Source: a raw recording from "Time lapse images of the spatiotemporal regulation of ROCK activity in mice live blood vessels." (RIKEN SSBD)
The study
Subcutaneous arterioles of living mice were imaged by two-photon microscopy before and after focal laser ablation, used as a model of vasospasm. Mice expressed FRET biosensors for ROCK, ERK or PKA, or a calcium sensor in smooth muscle; some received fasudil, hexamethonium, atropine or PBS.

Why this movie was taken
It is one of several ROCK-sensor recordings with hexamethonium (ganglionic nicotinic blocker, presumably given beforehand; dose unknown), alongside control and other drug groups. Top: grey, total sensor fluorescence (structure, not activity). Bottom: FRET/CFP ratio relative to baseline, blue 0.8, green 1.05, red 1.3 (higher = more ROCK activity), dimmed where signal is weak, grey where a detector saturated. One optical plane, 145 x 36 µm, 0.284 µm/pixel; 41 frames, 5.01 s apart, 0 to 200 s. Frames 1-10 are baseline; 11-16 are black (no images). Ablation is inferred to fall in this pause and was not imaged; imaging resumes at frame 17 (79 s). Presumed target: 53% across, 29% down the field. The sensor is not specific to smooth muscle; the ratio is uncalibrated and unreliable in burned tissue and flowing blood. Focus, position or ratio may drift; no motion correction.

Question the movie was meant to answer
With hexamethonium given, do vessel shape and ROCK activity differ before and after focal laser ablation, and if so where and when?

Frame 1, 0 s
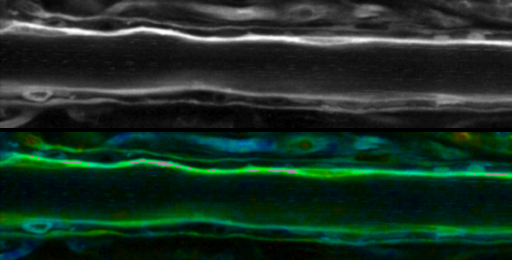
This is a small arteriole in living mouse skin, cut lengthwise. Endothelium lines its lumen, and circumferential smooth muscle sets its calibre, surrounded by adventitial cells. Contraction normally depends on calcium driving myosin light-chain kinase, while RhoA-activated ROCK inhibits myosin phosphatase and so sustains tone. Sympathetic fibres can add constrictor drive, and hexamethonium blocks nicotinic transmission in the autonomic ganglia that feed them. The coming ablation therefore tests whether a focal injury can still raise ROCK activity and narrow the vessel without ganglionic relay. Locally released mediators, direct smooth muscle injury and axon terminals in the wall would all escape the block.

At baseline the arteriole is open, with an unobstructed lumen roughly 15 µm wide in this plane and gently undulating but nearly parallel walls; faint short streaks in the lumen probably come from flowing blood. ROCK ratio along both walls sits near the middle of the scale, with no focal hotspot at the presumed target, though saturated stretches of the brighter wall cannot be read. Perivascular cells, including a ring-shaped profile in the opposite wall, mostly read somewhat lower. The sensor is not muscle-specific, so the thin bright wall line may combine endothelium and muscle. One frame cannot show how much tone hexamethonium has removed.

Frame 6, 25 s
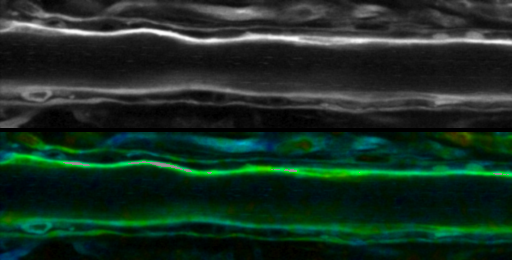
The arteriole holds a steady diameter through these 25 s of baseline: both walls keep their contours, and the lumen stays about 14-16 µm wide with no local constriction. Smooth muscle force therefore seems balanced against blood pressure, with neither spasm nor obvious slow vasomotion, although so short a window could miss a slow cycle. Faint streaks recur in the lumen, consistent with continuing blood flow.

ROCK ratio in the wall also stays near mid-scale. Parts of both walls read slightly higher by 20-25 s, but the shift is diffuse, about as small as the variation between frames, and comes with no narrowing, so I would not call it activation; slight focus or ratio drift could explain it. The perivascular cells still mostly read lower than the wall. Without a pre-drug recording, this stability cannot be credited to hexamethonium, but it gives a quiet reference for any later response to injury.

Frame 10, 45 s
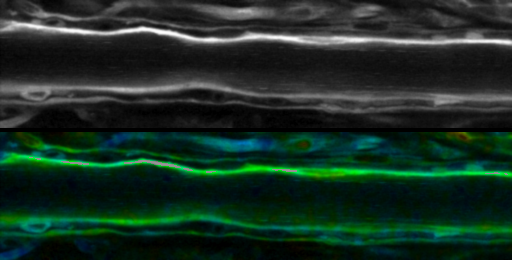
The arteriole ends its 45 s of baseline still open and steady: both walls keep their contours, and the lumen remains about 14-17 µm wide with no progressive narrowing or dilation. Smooth muscle tone and distending pressure still appear balanced. Faint, changing streaks in the lumen fit continued blood flow, though they do not measure its speed.

ROCK ratio also stays near mid-scale in the readable wall. A stretch of the wall opposite the presumed target, nearer the ring-shaped profile, reads marginally higher at 40-45 s, but it is within the frame-to-frame variation and comes with no local inward movement, so it is not evidence of a ROCK-driven contraction. The perivascular cells keep their mostly lower readings, with no spreading change.

This is the last image before the pause, so any narrowing or ROCK rise clearly beyond these small fluctuations when imaging resumes would be new, though its first seconds would be missed.

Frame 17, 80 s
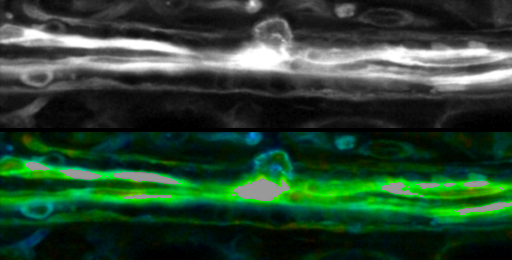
The arteriole has clamped almost shut during the unimaged pause, so an intact ganglionic relay does not seem to be required, if hexamethonium was effective. Both walls have moved inward along the whole field: the lumen has shrunk from about 15 µm to slits of roughly 2-3 µm on either side, with no resolvable lumen at the injury. The wall is thicker, and a wider gap separates it from the outer adventitial line opposite the target, fitting smooth muscle shortening rather than outside compression. A shifted plane may contribute, but the ring-shaped profile persists and has moved with the wall.

A saturated mass capped by a blister-like ring, probably burned tissue with a bleb or bubble, marks the ablation site; its ratio is unreliable. Elsewhere the readable wall stays near mid-scale, without a clear ROCK surge, though saturation hides much of it. Calcium-driven myosin phosphorylation probably started the spasm, perhaps spread by muscle depolarization or local mediators.

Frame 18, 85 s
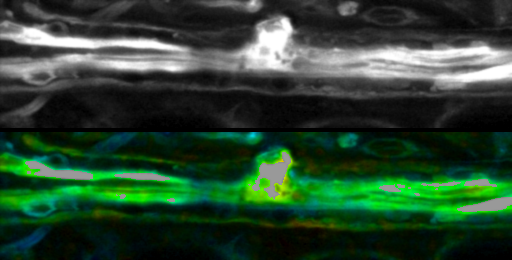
The arteriole stays clamped, with no sign of reopening: the outer wall edges and the gap to the adventitial line have barely changed. Beyond the injury on both sides, the former slit lumen now breaks into several fine parallel dark lines running lengthwise. This fits an inner lining thrown into longitudinal folds as the shortened muscle squeezes it, although the ring-shaped profile also looks flatter and dimmer, so a small plane shift probably contributes.

The clearest change is at the burn. Bright material now fills much of the blister-like ring, and the mass in the wall contains round dark holes, probably vacuoles or gas bubbles. Damaged tissue or leaked cell contents may have been pushed outward through the wall, but moving focus could mimic this.

The burn's high-ratio rim is not readable as ROCK activation. The adjoining wall stays near mid-scale, slightly lower right beside the burn, so still no ROCK surge accompanies the spasm.

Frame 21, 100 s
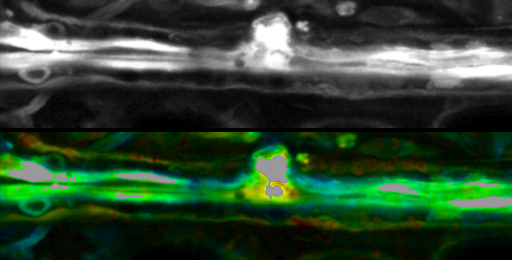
The arteriole tightens a little further instead of relaxing. On the side of the injury near the ring-shaped profile, the slit lumen thins until the two inner surfaces meet at one point by 100 s; on the other side, the folds press closer together. Sustained smooth muscle force could do this by squeezing the lining into contact. But the ring-shaped profile is rounder again while an oval cell near the adventitia fades, so a changing plane contributes, and the 85 s folds may also be partly plane-dependent.

Beside the burn, a speck appears at 90 s and becomes a small cluster of rounded bodies by 100 s, perhaps blebs from an injured cell or leaked material.

ROCK ratio in the contracted wall still shows no surge, and falls along the wall flanking the burn. Thin adventitial strands, in contrast, read progressively higher, including opposite the burn. Stromal cells might be activating ROCK, but signal there is weak and background could skew the ratio.

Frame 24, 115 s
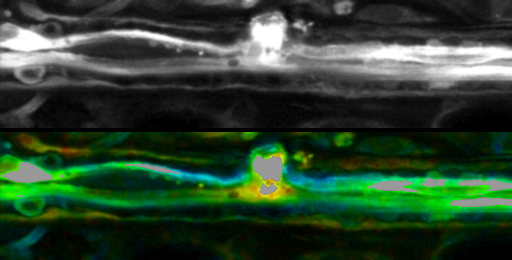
The arteriole completes its spasm, then begins to let go on both sides of the burn. Until 105-110 s it still tightens: the end by the ring-shaped profile seals, and beyond the burn the vessel shrinks to about 8 µm between its outer edges. Between the sealed end and the burn, the slit then swells by 115 s into a spindle-shaped pocket about 7-8 µm wide. The stretched wall thins and its longitudinal folds smooth out, supporting compression folding. In the same 5 s the vessel beyond the burn loosens to about 9-10 µm across, still without a clear lumen. Such a late, abrupt turn suggests that pressure has overcome weakening muscle force. The pocket looks closed at both ends, so fluid probably enters outside this plane or through channels too fine to see; a small plane shift may exaggerate the change.

Rounded bodies of about 1 µm now dot the inner lining near the burn. They may be adhering platelets or endothelial blebs.

ROCK ratio in the readable wall opposite the injury has crept to about 3-8% above baseline by 105-110 s, then drops about 4% as the pocket opens. The injured-side wall toward the burn falls further, to about 10% below baseline. This could be ROCK activity following tone, but stromal cells rose as much, so shared drift or background may contribute.

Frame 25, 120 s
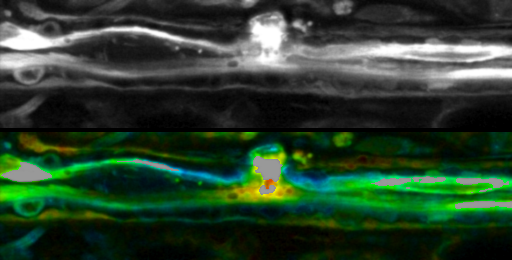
The segment nearer the ring-shaped profile keeps dilating, so the 115 s opening was the start of a sustained local release. Its lumen widens from about 7-8 to 9-10 µm within 5 s as both walls bow outward, and the thinned far wall moves closer to the adventitial line. Pressure is probably stretching muscle whose force is fading; wall tension falls as radius shrinks, so a closed vessel can resist reopening and then yield quickly. The burn stays shut, and the pocket still tapers to a narrow neck at its other end, now just parting by 1-2 µm.

Beyond the burn, loosening continues more slowly. A thin fold of lining separates clearly from the injured-side wall, enclosing a lens-shaped space beside a dark slit about 2-3 µm wide. The outer wall edges also spread, so this is probably real yielding rather than only a plane shift.

ROCK ratio in the opposite wall of the first segment is back near mid-scale, a few percent below its 110 s level, while the injured-side wall toward the burn reads about 10% under baseline. Beyond the burn it stays mid-scale. The drop may accompany relaxation, but the thinner wall also admits more background.

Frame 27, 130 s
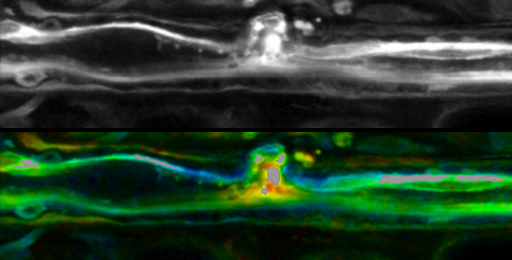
The arteriole keeps reopening on the ring-shaped profile's side, and the release now reaches the narrow neck at the pocket's far end. That neck widens steadily from roughly 1-2 to about 5-6 µm, while the pocket reaches about 12-13 µm and extends toward the still-shut burn. The thick wall at the neck thins, and the ring-shaped profile flattens as the wall moves outward, fitting pressure stretching yielding muscle; a small plane shift may add to this.

Beyond the burn, the lining fold lies closer to its wall because the slit beside it is widening, from about 2 to 3.5 µm, and the outer wall edges spread by about 1 µm. The loosening there thus continues, but far more slowly, suggesting muscle that holds more force or receives less pressure.

At the burn, the bright mass breaks into separate clumps, and a short strand with small bodies projects from the nearby lining into the lumen. It may be adhering platelets or detached endothelium.

ROCK ratio in the newly readable neck wall slips by about 3-5% toward baseline since 115 s, and stays low in the injured-side wall beside the burn. The neck's small fall fits its opening, although much of that wall was saturated earlier.

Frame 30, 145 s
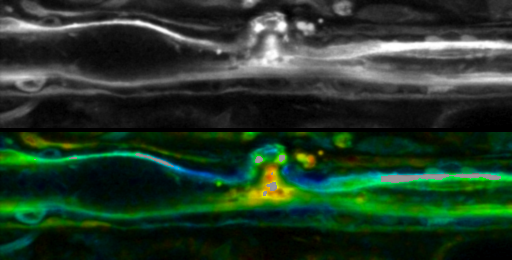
The arteriole's release spreads further from the burn, turning the narrow neck by the ring-shaped profile into a broad channel. The neck widens from about 5-6 to 11 µm, while the pocket goes from about 13 to 15 µm, regaining its baseline calibre with a slowing pace. Slowing is expected as stretched collagen and elastin begin to share the load with relaxing muscle. The ring-shaped profile again moves outward with its wall, so the wall itself is yielding.

The burn stays shut. Beyond it the vessel remains much narrower, but its slit creeps from about 3.5 to 4.5 µm, leaving the lining fold near the wall. The burn may limit the pressure reaching that side, or its muscle may be holding more force.

The strand projecting from the lining shrinks to a stub by 145 s, perhaps washed away or out of plane. The burn's core narrows and dims, perhaps losing material.

ROCK ratio in the neck wall settles within about 1-2% of mid-scale readings near 1.0 as it opens, completing a small fall. The injured-side wall flanking the burn stays low, so the two walls of one relaxing segment read differently; muscle release alone does not explain that.

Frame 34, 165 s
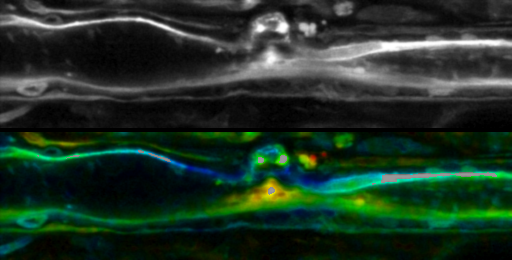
The vessel beyond the burn, loosening slowly until now, regains a single clear lumen. Its slits begin to merge at 150 s, and the lumen grows to about 9 µm by 165 s, tapering toward the still-narrow burn. It thus passes half its baseline calibre about 40 s after the other side. The lining fold spreads back against the wall, as expected if the muscle there is yielding. Any pressure block at the burn was therefore partial; pressure may pass through a channel outside this plane or arrive from the other end.

The first segment dilates past baseline, to about 18 µm against 15 µm. The excess comes from the injured-side wall, which bows about 3 µm beyond its original line while the opposite wall only regains its place. Resting tone may be lost on the injured side, although a changed plane could add to this. A small body, possibly a platelet, appears to travel along the lining toward the burn from 155 s at roughly 1 µm/s, suggesting rolling or slow near-wall flow.

The burn's core separates from its outer cap and shrinks. ROCK ratio in the newly opened vessel falls a few percent along the injured-side wall, gradually rather than abruptly; the opposite wall stays mid-scale or, near the burn, reads slightly high.

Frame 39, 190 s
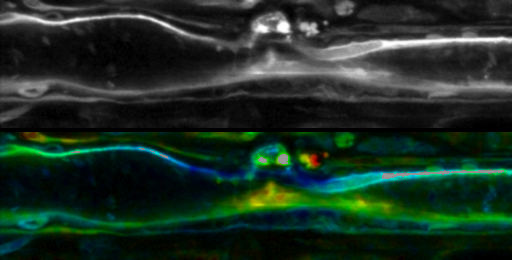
The vessel beyond the burn keeps dilating, from about 9 to 11 µm, as yielding muscle is stretched and its wall thins. The first segment slows as it approaches 20 µm, about a third wider than at baseline, so the burn and its shoulders are now the main bottleneck. There the bright core in the narrowed passage fades, and a dark channel becomes clearer beneath the outer cap. This fits loosening or loss of damaged material, but a small plane shift could do the same.

Blood moves again in the first segment, but barely. Several faint bodies, probably platelets or other blood cells, drift together toward the burn at about 0.5-1.5 µm/s, slow enough to be imaged as whole bodies rather than the streaks of baseline flow. Filling of the widening lumen could drive part of this. Beyond the burn, a kinked strand persists from 175 s, drifting about 3 µm toward the burn by 185 s and then 4-5 µm back; if unattached, it marks nearly stagnant fluid. It may be a platelet string or endothelial debris.

ROCK ratio drops slowly along the injured-side wall on both sides, while the opposite wall stays near mid-scale. High readings opposite the burn extend slightly along the wall, but damaged-tissue signal may contaminate them.

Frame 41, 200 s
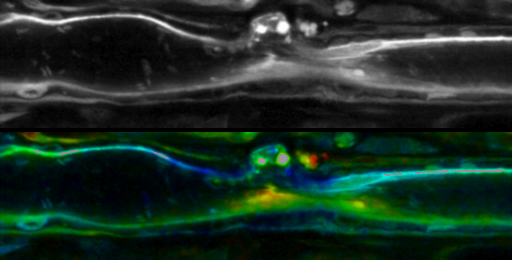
The arteriole ends the recording still reopening beyond the burn, where the lumen grows from about 11 to 12-13 µm and the thick wedge of wall at the burn's shoulder thins into separate layers, as expected of relaxing muscle being stretched. The burn remains narrow, with fine streaks now crossing the passage beneath its cap. The first segment levels off at about 20 µm, still bulging mainly on its injured side.

Bodies in the first lumen continue toward the burn at about 1.5 µm/s, now with larger clusters and rows of short parallel marks. The kinked strand beyond the burn has gone by 195 s, leaving that lumen nearly clear. Together these suggest that fluid is starting to pass the burn and flush the other side, but the passage itself shows no tracked particle. The streaked look of baseline flow has not returned.

ROCK ratio falls slightly further along the injured-side wall beyond the burn, and the high patch opposite the burn retreats along the wall. Spasm therefore developed and largely reversed despite hexamethonium, without a large ROCK rise in readable wall; activation during the pause or in saturated wall, and the drug's contribution, remain unresolved.

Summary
Arteriolar calibre reflects smooth muscle force balanced against blood pressure. Calcium-driven myosin phosphorylation normally starts contraction, and ROCK sustains it by inhibiting myosin phosphatase [PMC12650322]. From 0 to 45 s the vessel kept an open lumen of about 14-17 µm with near mid-scale ROCK ratio. By 80 s, after the unimaged pause, the wall had thickened and clamped along the whole field, leaving narrow slits and no resolvable lumen at the burn. It tightened further until 105-110 s.

Both sides then turned together at about 115 s but yielded at different speeds. The side near the ring-shaped profile ballooned at once, opened its neck by 130-145 s, regained baseline calibre by 145 s and overshot it. The side beyond the burn loosened slowly and gained a single clear lumen only from 150-155 s. By 200 s these lumens measured roughly 20 and 12-13 µm, while the burn stayed narrow. From about 165 s blood-borne bodies drifted toward the burn in the first segment at about 1 µm/s, far from the streaking flow of baseline. Pressure stretching fading muscle probably explains the thinning walls and unfolding lining. Readable wall showed only a small ROCK-ratio rise with closure and a small fall with release; the injured-side wall later read well below baseline.

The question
The movie answers partly. Shape clearly differs: the baseline lumen (0 s) is nearly abolished throughout the field at 80 s, reopens on one side by 115-145 s, and on both by 200 s, with narrowing left at the burn. ROCK is less certain. Readable wall is only a few percent above baseline at 80 s. Opposite the injury it peaks 3-8% above baseline at 105-110 s and returns to baseline as the lumen opens, following tone; but stromal cells rise as much, so shared drift or background cannot be excluded. The injured-side wall flanking the burn falls to about 10-15% below baseline by 120-200 s. High readings at the burn and in the opposite wall are untrustworthy or ambiguous. Closure onset and any early ROCK rise fall within the pause, and saturation hides much of the contracted wall. A control vessel recorded the same way also clamped and reopened, so hexamethonium does not abolish the spasm, but single vessels cannot measure its effect.

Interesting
1. The two sides began to release within about 5 s of each other, yet passed half calibre about 40 s apart, and the first overshot its local baseline by about a third, mostly by outward bowing of the injured-side wall. Muscle force may fade unevenly, or the burn may hold pressure on one side. I am confident of the order, less of the overshoot, since the plane changed. Volumetric imaging with flow tracers and smooth muscle calcium would test this.

2. The injured-side wall flanking the burn read low, while the opposite wall of the same relaxing segment did not. The decline began beside the burn while still clamped, so muscle stretch alone does not explain it. Another hexamethonium-treated vessel showed the same low injured side and high opposite patch. Local ROCK inactivation, sensor damage or bleaching, or background could cause it. Confidence is good for the pattern, low for the cause. A ROCK-insensitive sensor, separate channel intensities and fasudil would separate these.

3. Small bodies dotted the lining near the burn by 115 s, and a strand projected there by 130 s. They could be platelets, whose thromboxane and serotonin can prolong constriction, or endothelial blebs; in a control vessel a mass of small bodies, resembling a platelet plug, built up beside the burn. Identity is uncertain; platelet and endothelial labels, then platelet depletion, would test it.

